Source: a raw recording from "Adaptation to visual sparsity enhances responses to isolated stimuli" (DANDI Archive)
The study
The authors image genetically targeted neurons of the motion-vision pathways in the optic lobe of living, head-fixed Drosophila by two-photon microscopy while the fly views light and dark patterns. They ask whether and how responses depend on stimulus sparsity, that is, whether contrast changes are rare and isolated or dense.

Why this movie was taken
It is one of many recordings across cell types and flies, not chosen for what it shows, and may be uneventful. Mi1 neurons (ON-pathway medulla cells) of a 2-7 day old female express GCaMP6f (metadata: +;UASGC6f;R19F01), brighter when calcium rises. Top: fluorescence. Bottom: change from each pixel's median in this clip (grey none, white brighter, black dimmer). One optical plane; first 59.69 s of 15 min; 195 frames, each averaging 4 raw frames, about 0.31 s apart at the stated 13 frames/s (the file also gives a conflicting rate of 3). Background subtracted and smoothed; large alignment jumps undone in 16 raw frames. Remaining whole-image jumps are not neural activity; paired black and white edges may be tissue motion, faint stripes stray stimulus light, and speckle photon noise. Stimulus identity and times, and the spatial scale, are not recorded; the picture may be rotated or mirrored.

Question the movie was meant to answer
Does calcium in Mi1 neurons change during visual stimulation, and if so where, when and in which direction?

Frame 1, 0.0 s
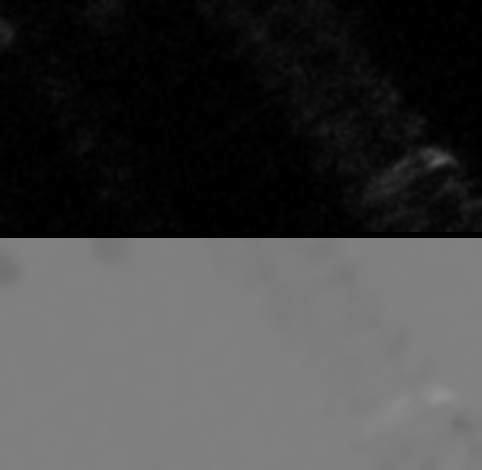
Mi1 neurons repeat once per column across the medulla, so together they form a map of visual space. From other work, each Mi1 sends a fibre through the medulla with arbors near layers M1, M5 and M9/10. L1 releases glutamate onto it, which inhibits Mi1. Light hyperpolarizes L1 and lifts that inhibition, so Mi1 depolarizes, calcium enters and GCaMP6f brightens. Mi1 then passes this ON signal to T4, the first direction-selective ON cells. The experiment asks whether this calcium signal depends on how sparse the contrast changes are.

Here the Mi1 population is mostly at low calcium. A broad, dim, mottled band crosses the plane, probably one layer of arbors, and a fainter strip runs roughly parallel to it across a dark gap, possibly another layer. I cannot assign layers from this frame. At one end of the broad band, a streaky group of fine parallel processes with a bright tip is the strongest signal and sits modestly above its clip median, so these neurites may hold raised calcium already. A small tissue shift could also contribute, since a darker patch lies beside the tip. Two spots at the edge of the fainter strip are below their medians, which suggests they are brighter at other times. A single frame cannot link any of this to a stimulus.

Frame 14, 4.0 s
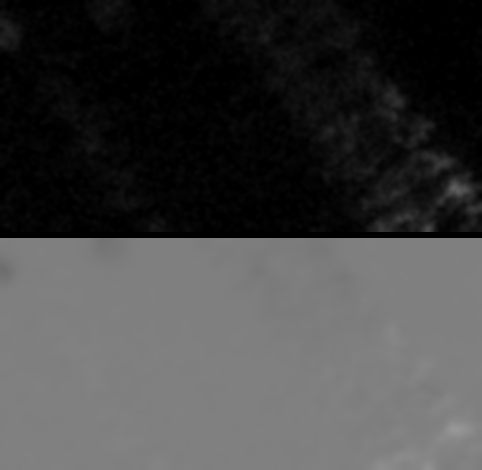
Mi1 calcium first rises and falls in discrete groups of neurites, then starts to climb more widely. By 0.6 s the streaky group has brightened further, joined by neighbours at that end of the band and by a separate patch on the band's outer edge, with a weaker partner deeper in the band. These signals peak near 0.9 s, are fading by 1.8 s and are near their low level by 2.8-3.4 s. At 4.0 s a second rise begins. It is strongest in the patch next to the earlier bright tip, which has nearly quadrupled, while the middle of the band rises less than twofold and the far end by about a quarter.

Because the sites stay in place while their relative strengths change, calcium explains this better than the tissue shift I raised earlier. Local brightening probably drove the first response in a few columns, with clearance of calcium and GCaMP6f kinetics shaping the decay. The paired patches could be two arbor levels of the same column, so the broad band may span more than one layer. The fainter strip stayed flat during the first response, and stimulus timing remains unknown.

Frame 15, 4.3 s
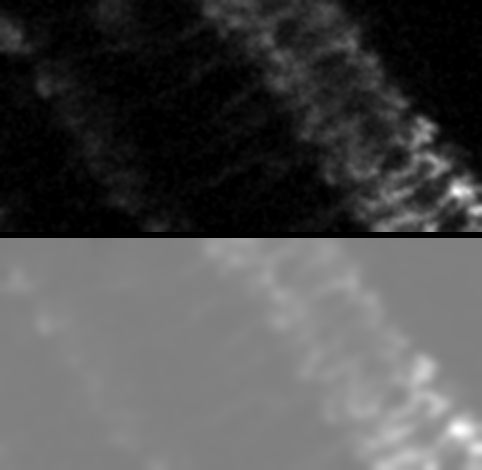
Calcium now rises across nearly the whole imaged Mi1 population within about 0.3 s. The broad band brightens along its length to roughly six to nine times its resting level, most strongly in the patches already rising at 4.0 s. Fine processes also appear across the dark gap. The fainter strip brightens four- to sixfold, so it too responds, though its absolute signal is weak.

Near-synchronous recruitment of many columns suggests a wide-field or dense brightening that releases Mi1 from L1 inhibition, though the stimulus is unrecorded. The band's two bright margins, joined by streaks, could be the M1 and M5 arbors, with the gap fibres running on to M9/10 in the strip. Mi1 would then carry the signal through its depth toward T4. Unlabelled tissue beyond the band brightens by only about 1% of the band's gain, far too little for stray light to explain the rise, but the sharper texture means a small focus shift could add to it.

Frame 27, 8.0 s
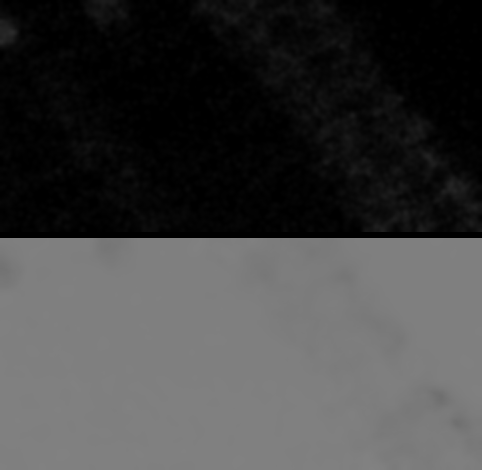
Mi1 calcium falls from the population-wide rise, climbs again across the same arbors, then returns to near its resting level. The first rise peaks at 4.6 s and has fallen by about two fifths at 4.9 s. The outer patch and bright tip are among the first to recover, from 6.2 s. By 6.5 s the whole band, the gap fibres and, faintly, the second strip are raised to about three quarters of the first peak. Most of this is gone by 7.4 s.

This repeat weakens the focus-shift explanation I raised. Two wide-field brightenings about 2 s apart could explain it. During each rise, unlabelled tissue carries a very faint step of about a second, probably stray stimulus light. Calcium is already falling before the step ends, which fits the transient ON response reported for Mi1 during sustained light (PMC6845231). The smaller second peak might reflect adaptation. The rounded spots at the strip's edge also rise each time, by roughly two- to fivefold, and fade more slowly than the band. Two rises do not establish a rhythm.

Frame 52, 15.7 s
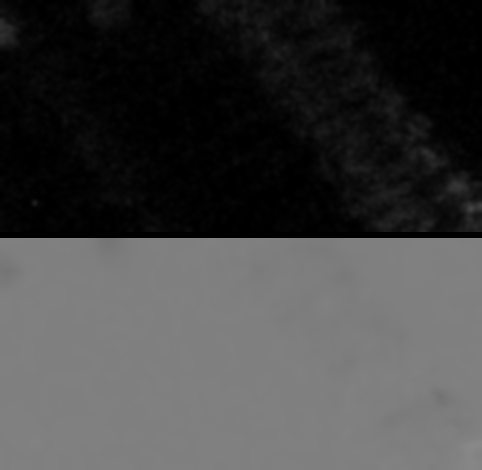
Mi1 calcium goes through four more population-wide cycles, peaking near 8.6, 10.7, 12.7 and 14.8 s and falling back to near its resting level between them. With the two earlier rises this makes six, spaced a regular 2.0 s apart. Each recruits both margins of the band, the gap fibres and, weakly, the second strip. At 9.2 and 13.2 s the population is on its way down, and the streaky neurites stand out only because they peaked highest.

So regular a cycle is probably imposed by alternating wide-field brightening and darkening. The faint background step in unlabelled tissue supports this, being present for about a second in each cycle and absent for the next. Mi1 calcium peaks within about 0.5 s of the step's onset and has lost more than half its gain before the step ends. Feedback inhibition from C2 is known to shorten Mi1's ON response (PMC13211874) and may help here. All column groups climb through the rise together, so no part of the map leads consistently. The rounded spots rise with every cycle, so the activity is not confined to the band.

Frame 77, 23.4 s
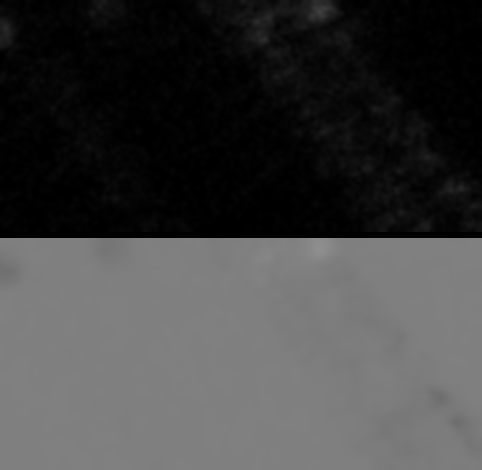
Mi1 neurons show a seventh evenly spaced, population-wide calcium rise, then rest for several seconds before a few columns at a new site respond. Near 16.7 s both margins of the broad band are raised along its length, most strongly at the streaky end, and the second strip brightens faintly. The peak is about three fifths of the first one, in line with the five before it, so most of the decline came early, as adaptation might produce.

By 18.2 s the band has almost reached rest, and it stays flat until 22.5 s, with no brief event in between. Sustained dark or unchanging light could keep Mi1 inhibited by L1. This resting level is about half the clip median, so a band that looks slightly below median is simply quiet. The tissue shifts at 22.2 s without any rise, so movement alone does not mimic these responses.

By 23.1 s calcium rises only at the end of the band opposite the streaky columns, in a strong outer-margin patch and a weaker inner one. This pairing fits two arbor levels of the same few columns, probably driven by local brightening in another part of visual space.

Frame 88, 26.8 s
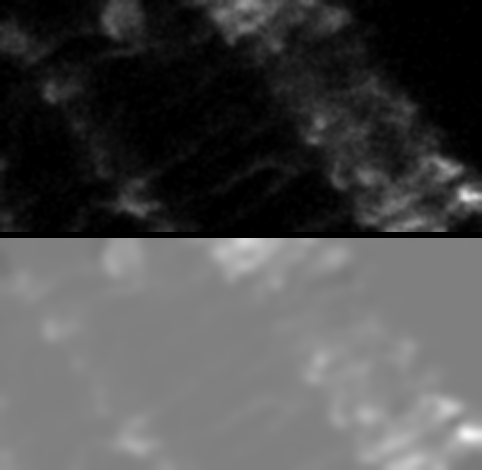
Mi1 calcium now rises in separate groups of columns before nearly the whole imaged population joins in. The far-end response seen at 23.4 s is gone by 24.0 s. The streaky columns then rise weakly, peaking near 24.6 s, and as they fade a middle group starts at 25.5 s and is strong by 26.2 s. This order, from one end to the other and then the middle, fits isolated brightenings at different points in visual space better than one smoothly sweeping edge.

The middle group gives the clearest evidence yet for whole-column signalling. At 26.2 s both band margins, a faint gap fibre and a compact patch in the second strip are raised together, as expected if the strip is M9/10.

By 26.8 s both ends of the band, the gap fibres and the strip are bright, probably from wide-field brightening, while the middle group's outer arbors have already dimmed, perhaps through local adaptation or inhibition. A rounded spot by the strip also brightens strongly. The tissue is displaced at 26.5-26.8 s, but a similar displacement at 22.2 s left calcium at rest, so movement alone does not explain these gains.

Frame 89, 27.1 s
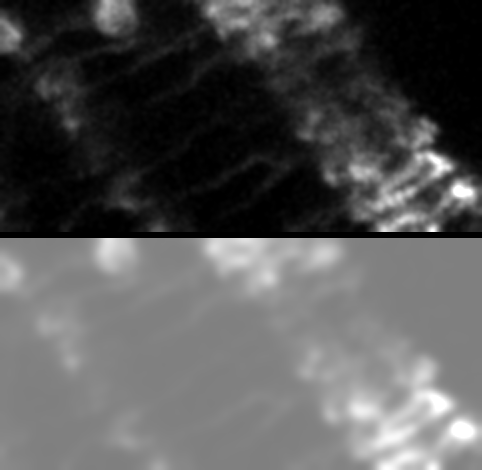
Mi1 calcium keeps climbing in the population-wide response, but unevenly. The columns at the streaky end rise most within 0.3 s: their outer arbors, bright edge tip and the parallel fibres joining the band's margins all stand out together. The opposite end also strengthens, and more gap fibres become visible, consistent with calcium rising along whole columns after release from L1 inhibition.

The middle group does not follow. Its outer arbors stay comparatively dim, and its compact patch in the second strip, bright at 26.8 s, is now fading. Earlier activation may have left these columns adapted or inhibited, or their local stimulus may simply have ended.

The whole tissue has shifted slightly and the fibres look sharper, so refocusing may add to the increase. It could also contribute to the stronger signal in two rounded structures by the strip, whose identity is uncertain. However, a uniform shift does not readily explain the strip brightening in some places while fading in the middle group.

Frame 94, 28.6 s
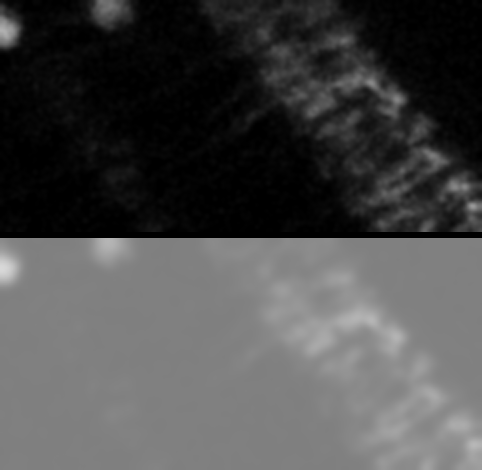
Mi1 calcium drains out of the population-wide response over about a second, and then a subset of columns rises again. The broad band is near its peak at 27.4-27.7 s, with its middle partly filling in, and falls steeply by 28.3 s. The streaky columns remain strongest during the decay, perhaps because they peaked highest. The second strip peaks near 27.1 s, a few tenths of a second before the band, and so is already dim at 27.7 s. It then falls at a rate similar to the band's, so nothing suggests faster calcium clearance in the presumed M9/10 arbors. These arbors may have been driven earlier or more briefly, although the tissue shift could contribute.

At 28.6 s, while both ends keep falling, columns in the middle of the band brighten at both margins. A gap fibre and a faint patch in the strip join them, suggesting another whole-column response, probably to local brightening. They overlap the earlier middle group, so any adaptation or inhibition there was brief.

One rounded structure by the strip brightens further at 27.4 s and stays bright as the band fades, so its signal does not simply follow the columns.

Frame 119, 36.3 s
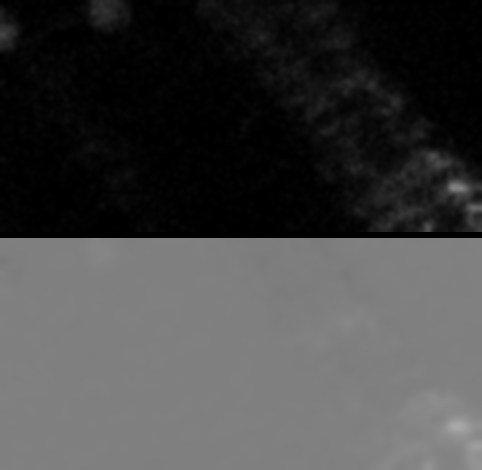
Mi1 activity breaks from a population-wide state into separate column groups that take turns. The middle group peaks at 28.9 s, about twice as bright as at 26.2 s, at both margins and between them, while the ends keep draining. By 29.8 s only this group stays raised. From 31.1 s the far end responds, reaching toward the middle by 31.7 s, and the streaky columns peak at 32.0 s. Weaker rises follow: the streaky columns again near 33.8 s, a narrow middle group at 34.5 s, and the streaky end, mainly its outer edge tip, at 36.0 s.

Local brightenings at different points in visual space probably release a few columns at a time from L1 inhibition. Columns not responding return to their resting level but do not fall below it, so no inhibitory surround or local darkening is visible here. The bright edge tip at 33.8 s is a fresh rise rather than a slow decay, since it had dimmed by 33.2 s.

The second strip barely follows even the strong middle response at 28.9 s, so its signal is not a simple copy of the band's. The rounded structures fade gradually over about two seconds rather than with the columns.

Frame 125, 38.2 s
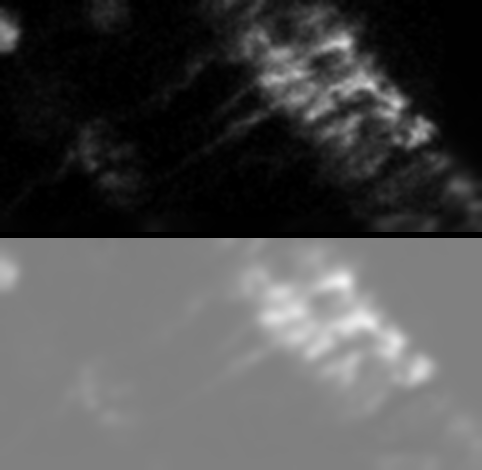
Mi1 calcium moves from the streaky columns to a large block of columns in the middle and toward the far end of the band. The streaky response, edge tip included, is nearly gone by 36.9 s. A faint rise begins at 37.2 s, and by 37.5 s the middle arbors are clearly raised at both margins. The response then widens to both sides, becoming strong by 37.8-38.2 s. The streaky columns were imaged and quiet at 37.8 s; at 38.2 s alignment fill covers their outermost part, so only those further in can be trusted, and these are still near median. Brightening over an extended but bounded part of visual space could release these columns from L1 inhibition. The widening may reflect a moving or growing stimulus, or weakly driven columns becoming detectable later.

Gap fibres strengthen from 37.5 s, and the second strip appears clearly only at 38.2 s. This again supports whole-column signalling, but the delay may reflect weaker signal in the presumed M9/10 arbors or a slight refocus rather than slow conduction. The two rounded structures diverge, one brightening and the other fading, so tissue movement may contribute there.

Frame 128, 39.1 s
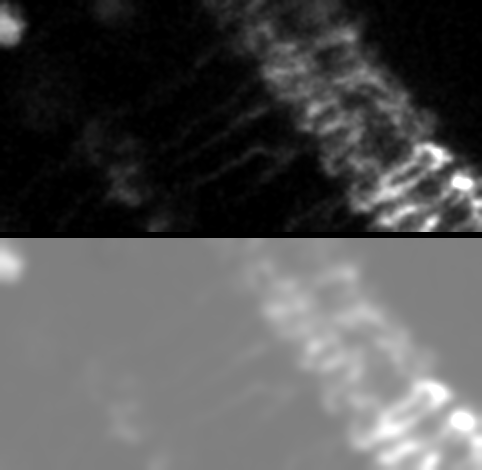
Mi1 calcium shifts along the map of columns, from the middle block toward the streaky end. The streaky columns begin to rise at 38.5 s, are strong by 38.8 s and are the brightest by 39.1 s, from outer arbors and edge tip to the inner margin. Meanwhile the middle columns lose only about a quarter of their peak and the far-end columns nearly half, so the two groups overlap. Activity at deeper levels shifts the same way: gap fibres nearer the streaky end become visible as others fade, and the second strip's brightest patch moves in that direction.

This matched displacement supports the strip being the deeper arbors of the same map of columns, probably M9/10. A bright edge or patch moving across visual space, releasing successive columns from L1 inhibition, now explains the widening at 38.2 s better than late detection does. However, the streaky columns rise almost together, so a second, separate brightening remains possible. Tissue movement sharpened the fibres at 38.5 s, but refocusing alone would not readily explain one group rising while its neighbours fall.

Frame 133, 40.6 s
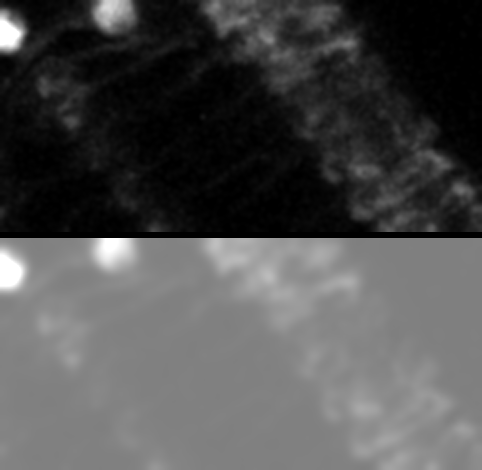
Mi1 calcium does not stay at the streaky end. It spreads to more column groups, then drains away. The columns beside the streaky group brighten at both margins by 39.4-39.7 s, and the far end rises from 39.7 s and is strong by 40.0 s, while the middle keeps dimming. This recruitment at two separate places makes the single moving edge I favoured at 39.1 s less likely than several brightenings, each releasing local columns from L1 inhibition. Most of the band falls steeply by 40.6 s, leaving the far end modestly raised.

Far-end gap fibres strengthen at 40.0 s, and the second strip brightens at its matching end, again supporting whole-column signalling. That strip patch peaks about 0.3 s after the far end and then decays at about the same rate, so it outlasts much of the band's signal only slightly.

Both rounded structures brighten strongly as the band fades, and a curved process appears beside them. They may be a different labelled neuron, or tissue moving into focus.

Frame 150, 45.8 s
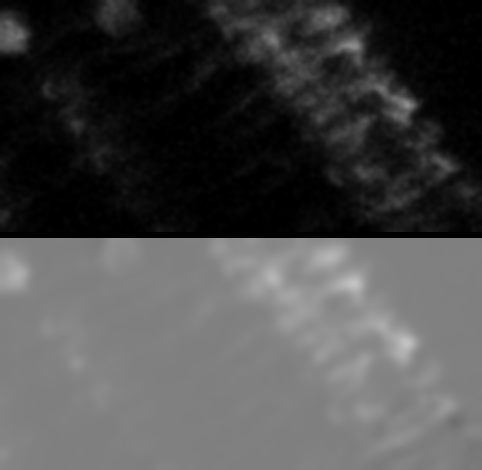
Mi1 calcium finishes draining from the last response and rests for about a second and a half; then the columns respond again in succession. The broad band is near its median by 41.5 s and at its resting level from about 42.2 to 43.4 s, as expected if L1 inhibition returns in darkness. A small rise at the far end comes and goes around 44.0 s. The streaky columns then rise, led by the edge tip, peaking at 44.9 s. The middle group follows from 45.2 s and the far end from 45.5 s. By 45.8 s the tip has faded, while the middle and far-end columns are bright at both margins, with gap fibres and the second strip joining weakly.

This order is the reverse of the shift seen around 39 s. The steady succession from one end to the other over about a second fits an edge crossing visual space, though separate brightenings remain possible. A slight tissue shift may explain the dark spot beside the tip.

Both rounded structures fade smoothly, with a time constant of about 1.3-1.5 s against roughly 0.6-0.8 s in the band. That fits slow calcium clearance in larger compartments, perhaps of other labelled neurons, better than the movement into focus I suggested.

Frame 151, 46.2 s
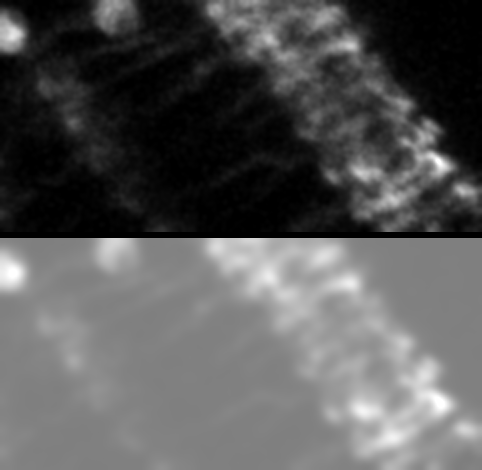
Mi1 calcium spreads within about 0.3 s from the middle and far-end columns to nearly the whole imaged population. The streaky columns change most: their edge tip, the parallel neurites and the inner-margin arbors go from weak to the strongest signal in the band, a gain of more than fourfold. They had been active at 44.9 s and mostly faded by 45.5 s, so any adaptation there does not prevent a strong second response about a second later. A wide-field brightening that releases many columns from L1 inhibition at once probably explains this better than an edge moving along the map.

The middle group's outer patch, strongest at 45.8 s, changes little by comparison. Its response may already be near its peak, or these columns may be adapted or inhibited. More gap fibres appear and the second strip strengthens two- to threefold, again fitting whole-column signalling.

Fibres look sharper after a slight tissue shift, so refocusing may add to the rise. Both rounded structures brighten abruptly too, so movement into focus, which I had discounted, remains possible for them.

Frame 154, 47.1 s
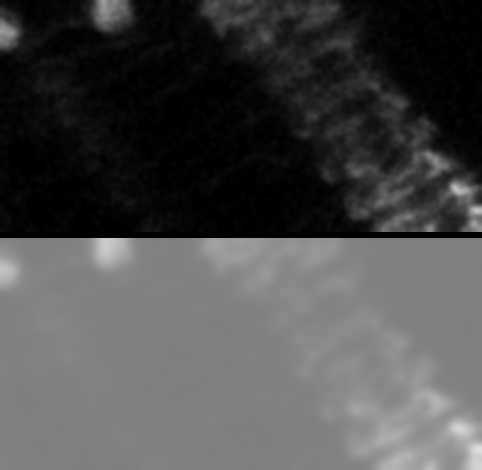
Mi1 calcium drains from the population-wide response, but the columns do not decay together. By 46.5 s the middle and far-end arbors are already dimming, while the streaky columns are still rising. The terminals just beyond the edge tip, weak at 46.2 s, become one of the strongest signals and hold through 46.8 s. By 47.1 s the middle and far end have lost about two thirds of their gain and the streaky neurites about half, and only the outermost streaky terminals remain near their peak.

This late peak at the end of the imaged map suggests that release from L1 inhibition reached those columns last. It partly revives the moving edge I disfavoured at 46.2 s, although a separate local brightening remains possible. A small tissue shift and sharper fibres may exaggerate the gain, but they would not readily explain opposite changes along the band.

The gap fibres and presumed M9/10 strip fade with the middle and far-end columns. Both rounded structures fade more slowly than these columns, one losing about a third of its gain and the other about half.

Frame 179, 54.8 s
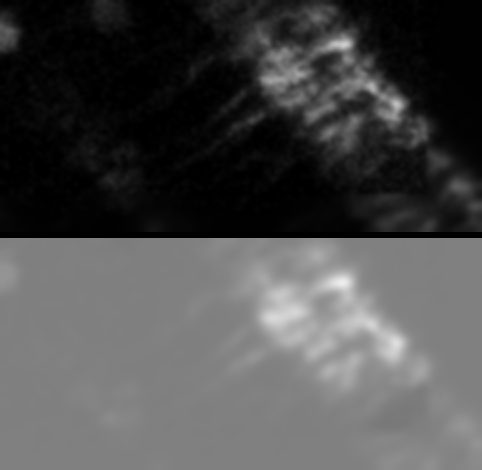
Mi1 calcium switches from the streaky columns to a block in the middle and far end, falls quiet, then returns strongly in the middle. The middle climbs from 47.4 s and peaks at 48.0 s, higher than at 46.2 s, while the streaky end drops to near rest. Its earlier dimming was therefore not lasting adaptation. Gap fibres join, but the second strip barely responds although it was bright at 46.2 s, so the presumed M9/10 arbors do not simply mirror the band.

By 49.5 s nearly all of this has drained, and the band rests from about 49.8 to 50.8 s, probably as L1 inhibition holds Mi1 down. A weak rise then starts at the far end at 51.1 s, touches the middle and reaches the edge tip and streaky columns by 52.6 s, as a faint edge moving along the map might produce.

At 54.8 s the middle is strong again, with gap fibres and a faint patch in the second strip. The block ends near the same place as at 48.3 s, so a bounded brightening probably reached similar visual space twice. The streaky end is unreliable here because its blurred, cut-off texture suggests alignment fill.

Both rounded structures have largely faded by 51.1 s.

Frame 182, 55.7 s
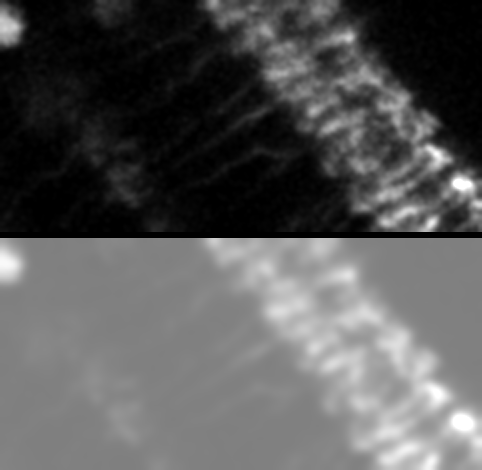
Mi1 calcium spreads from the middle block in both directions until nearly the whole imaged population is active. The far-end columns strengthen from 55.1 s. The streaky columns are clearly raised by 55.4 s and strongest by 55.7 s, from edge tip through parallel neurites to inner margin, while the middle arbors level off or dim slightly.

Alignment fill obscures the outermost streaky columns until about 55.1 s, so their onset is uncertain. However, the columns just inside that border were genuinely imaged and quiet at 54.8 s, then filled in over the next frames, so the spread is not only an artefact. The middle also led the streaky end near 38-39 s and 46 s. A growing or moving brightening that releases successive columns from L1 inhibition could explain this, as could separate local ones.

Gap fibres nearer the streaky end appear from 55.4 s and the second strip stays weakly raised, fitting whole-column signalling. One rounded structure brightens steadily while its partner barely changes, so its signal may be calcium, though sharper focus may contribute.

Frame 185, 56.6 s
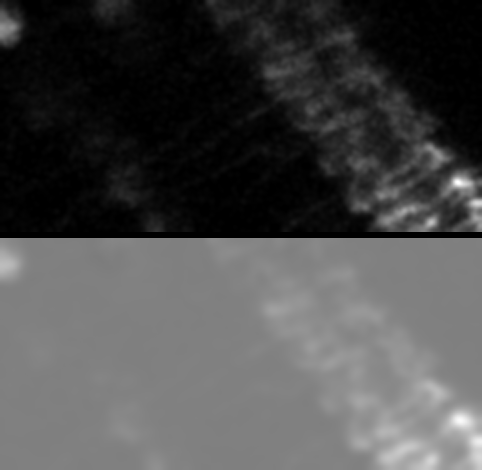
Mi1 calcium drains from the population-wide response over about a second, and the columns leave it in roughly the order they joined. The middle and far-end arbors dim steadily at both margins from 56.0 s and are only modestly raised by 56.6 s. The streaky columns, which peaked last, lose less, and the terminals just beyond the edge tip hold nearly steady. Returning L1 inhibition probably ends calcium entry, with GCaMP6f kinetics smoothing the fall. The lag at the streaky end repeats the sequence near 47 s and fits brightening that reaches those columns later, though their higher peak or slower clearance could also contribute.

Most gap fibres and the second strip fade too, but a small strip patch at the end nearest the streaky columns strengthens slightly. This agrees with the strip being deeper arbors of the same map, probably M9/10, although the signal is weak and the fibres of the outermost streaky columns seem to leave the imaged field before reaching the strip.

The bright rounded structure loses about half its gain in 0.9 s, a time constant near 1.3 s, while the far-end columns fall about twice as fast. It therefore still clears calcium slowly, as it did near 41-43 s.

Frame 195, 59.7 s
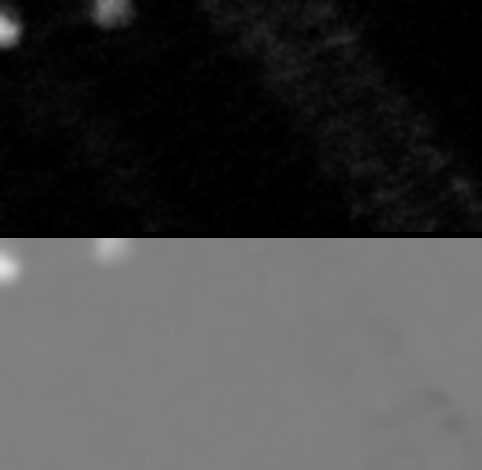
Mi1 calcium rebounds before the previous response has drained, first in the streaky columns and then in the far end, before the whole population falls quiet. The streaky columns rise again from 56.9 s and their neighbours by 57.2 s, when a weaker rise begins at the far end. Both ends are strong at 57.5 s, with the middle lagging. From 57.8 s the far-end columns lead, with their gap fibres and matching part of the second strip, while the streaky columns fade. Two brightenings at separate places, each lifting L1 inhibition locally, fit this better than one edge sweeping along the map, because the middle stays comparatively weak. The tissue shifts at 57.2 s, but refocusing would not readily reverse the balance between ends.

The far end fades last. By 59.7 s the streaky columns and middle are back near their resting level, as expected if L1 inhibition has returned, and only a trace of the far-end response remains.

Both rounded structures peak near 57.8 s and again outlast the band, fading with a time constant of about 1.6 s against about 0.55 s, consistent with slower clearance in larger compartments; whether they belong to Mi1 remains unknown.

